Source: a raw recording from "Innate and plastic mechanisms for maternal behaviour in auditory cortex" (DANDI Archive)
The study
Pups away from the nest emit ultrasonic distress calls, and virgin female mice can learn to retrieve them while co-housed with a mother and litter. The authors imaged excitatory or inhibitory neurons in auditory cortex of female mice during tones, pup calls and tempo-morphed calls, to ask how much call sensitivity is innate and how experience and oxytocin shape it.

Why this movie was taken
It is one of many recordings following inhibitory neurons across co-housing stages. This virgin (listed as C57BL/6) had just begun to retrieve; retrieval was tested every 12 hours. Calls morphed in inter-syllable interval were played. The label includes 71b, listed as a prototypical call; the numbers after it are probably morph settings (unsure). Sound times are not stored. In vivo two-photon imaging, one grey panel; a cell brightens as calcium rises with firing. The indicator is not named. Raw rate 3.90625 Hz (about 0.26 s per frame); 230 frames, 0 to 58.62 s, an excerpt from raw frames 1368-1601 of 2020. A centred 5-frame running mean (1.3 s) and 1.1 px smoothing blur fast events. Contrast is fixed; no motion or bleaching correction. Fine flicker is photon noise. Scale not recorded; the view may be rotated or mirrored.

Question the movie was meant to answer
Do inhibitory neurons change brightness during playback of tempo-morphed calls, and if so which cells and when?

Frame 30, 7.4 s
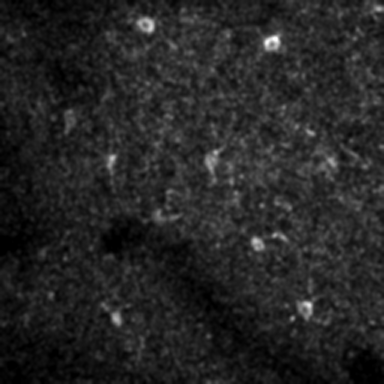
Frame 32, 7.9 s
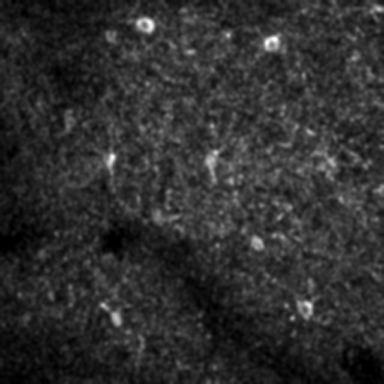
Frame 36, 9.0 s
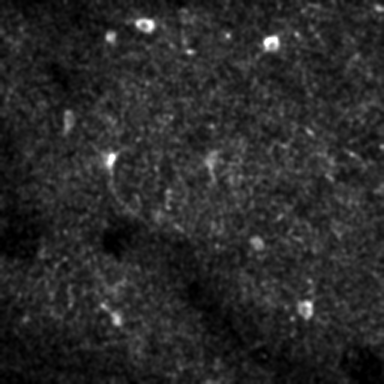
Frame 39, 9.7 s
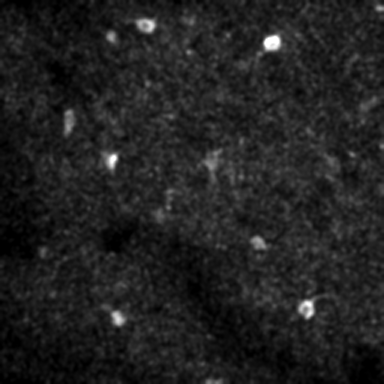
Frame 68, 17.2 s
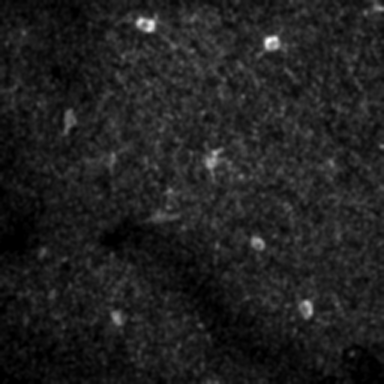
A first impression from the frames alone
The volleys may come in two repeating patterns: first and fourth alike, third and fifth alike. Seen: at 28.9 and 49.9-50.2 s a long oblique neurite lights toward the field edge, puncta stand beside the central cell's descending process, and the faint neighbour of the ring-shaped cell is absent or fading. At 8.2 and 38.9 s that oblique neurite is missing, a short bright neurite segment dominates, a different small oblique process appears beyond the central cell, and the faint neighbour is lit. The second volley, with the neighbour lit early, looks closer to the first type. The notes stressed similarity between volleys. Inference: two tempo morphs could recruit different inhibitory processes, or the tissue could settle at one of two depths.

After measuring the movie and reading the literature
Pup-call flashes differ; two classes not shown
Five pup-call playbacks lit a largely shared mesh of fine nerve fibres, with the third and fifth flashes differing slightly from the first and fourth, but five flashes with one in between cannot show two distinct repeating patterns.

What is missing comes first. Trial order is not stored, there is no z-stack, and the excerpt holds five volleys. Two classes cannot be told from a continuum with five points.

The movie shows five brightenings of a fine mesh of processes in auditory cortex of a virgin mouse that had just begun to retrieve pups. The first reader proposed two repeating patterns, first and fourth alike, third and fifth alike, caused by two tempos or two depths. The volleys keep to a 40-frame grid, seen clearly in 2 of 5 other movies, so they are probably sound-evoked.

With somata masked and frames aligned, volleys 3 and 5 are the most alike of 10 pairs, r=0.386 against 0.262-0.326, in every part of the field. Volleys 1 and 4 are unremarkable in raw similarity (0.291, equal to the cross-group mean). Yet once a single shared mesh of varying strength is fitted, 1-4 and 3-5 are the only two of 10 pairs with clearly positive residuals. The proposed grouping ranks first of 15 in 12 of 15 overlapping analysis choices, and fails in all 3 that use the falling phase, where 2-5 is the top pair. Its best possible p is 0.07. Volley 2 sits between.

The named features are graded. The oblique fibre is strong in 3 and 5, dim in 1, near the floor in 2 and 4, and also lights near 4 s between volleys. The ring cell's neighbour peaks partly at its own times. Eight of 10 features follow the claimed order, but four were found on the difference map itself and one is within noise.

Neither cause is shown. Two prototype movies suggest a fixed three-sound cycle; by extension five different sounds may each appear once here, which would rule out a repeated tempo, but that is inference. In the same field with prototypes, volleys at the same cycle position were barely more alike than others. Quiet tissue structure after the volleys does not group in this way (rank 4 of 15), which argues against lasting depth states; brief axial motion during a volley is untested, and one before-volley window was contaminated.

Averaging blurs the volleys and the excerpt removes repeats, but neither alone would make volleys 20 s apart match. The best account is a shared mesh with a modest graded difference over it. The nearest opened work reports differing ensembles on repeats of a sound; discrete states are also proposed. The source paper could not be opened. The full recording, comparing volleys five trials apart, would decide.

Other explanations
Percentages: the remaining 40% is shared as below; cause within the main account is left open.
Two true classes, from tempo or state (about 12%). For: best of 15 groupings; two positive residuals. Against: volley 2 between, raw 1-4 unremarkable, grouping lost in the fall, and probably no tempo repeats. Under a speculative label-order mapping the groups would be {600,1400} and {800,1800}, not slow against fast.
Chance grouping of unrelated trial differences (about 18%). For: n=5, best possible p 0.07. Against: residual intervals exclude zero across pixels.
Two depths, or brief axial motion (about 10%). Against: quiet structure 2.6-4.4 s after the volleys does not group this way (rank 4 of 15; 1-4 0.484, 3-5 0.473, cross 0.470-0.474). The before-volley window (1.8-3.6 s) also shows no grouping, but volley 4's is contaminated by the 36 s event. Quiet similarity falls with time gap (Spearman -0.31, p 0.02 on non-independent pairs), so slow change is somewhat detectable; small axial shifts were not calibrated and motion within a volley is not excluded.
Bidirectional brightness or noise effect makes no class (folded into chance): 3-5 remains highest after noise correction, though its interval overlaps other pairs.
Stimulus specificity as the cause: in rec_15980911 same-cycle-position volleys exceed others by only 0.018 raw [0.005, 0.031], 0.024 corrected [-0.025, 0.078]; weak, and prototypes rather than morphs.

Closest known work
PMC12685297 (opened in passages), nearest: repeats of one sound activate differing ensembles in auditory cortex. Same: sound responses vary in which elements join. Differs: cell bodies presumed mostly excitatory, tones, identified repeats. 
PMC4697675 (opened; an abstract): auditory cortex responses said to fall near a few discrete states that group sounds. Same: the two-pattern idea. Differs: population activity and a model, many sounds.
PMC7318612 (search abstract only): axial-motion artefacts in imaging of synapses; bears on the depth rival.
PMC7677212: source paper, not openable.
Left as new: only a description of graded differences among five volleys in fine processes of inhibitory neurons, in one mouse.

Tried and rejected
In-plane drift (1.1 px or less, realigned). One fibre driving the 3-5 match (masked). Pure shared mesh of varying strength (two positive residuals). All-or-none oblique neurite. Depth grouping in quiet windows (none). Pattern transfer to rec_15980911 (volley r 0.01-0.06, quiet r 0.13; probably another plane or day). rec_15981057 as a control for grouping (split reliability 0.02-0.10).
Processing: the 5-frame mean merges a volley of about 1.8-2.0 s into few independent samples and blurs early and late phases; smoothing, 8-bit contrast and gamma alter r but cannot alone create a match between volleys 20 s apart. The excerpt holds one possible five-sound cycle, so it removes the repeats needed for the test.
Corrections to my first draft: 1-4 now has support from the residual test; the (311,157) segment follows the claimed order but within noise; the before-volley window starts 1.8 s, not 1.5 s, before the peak.

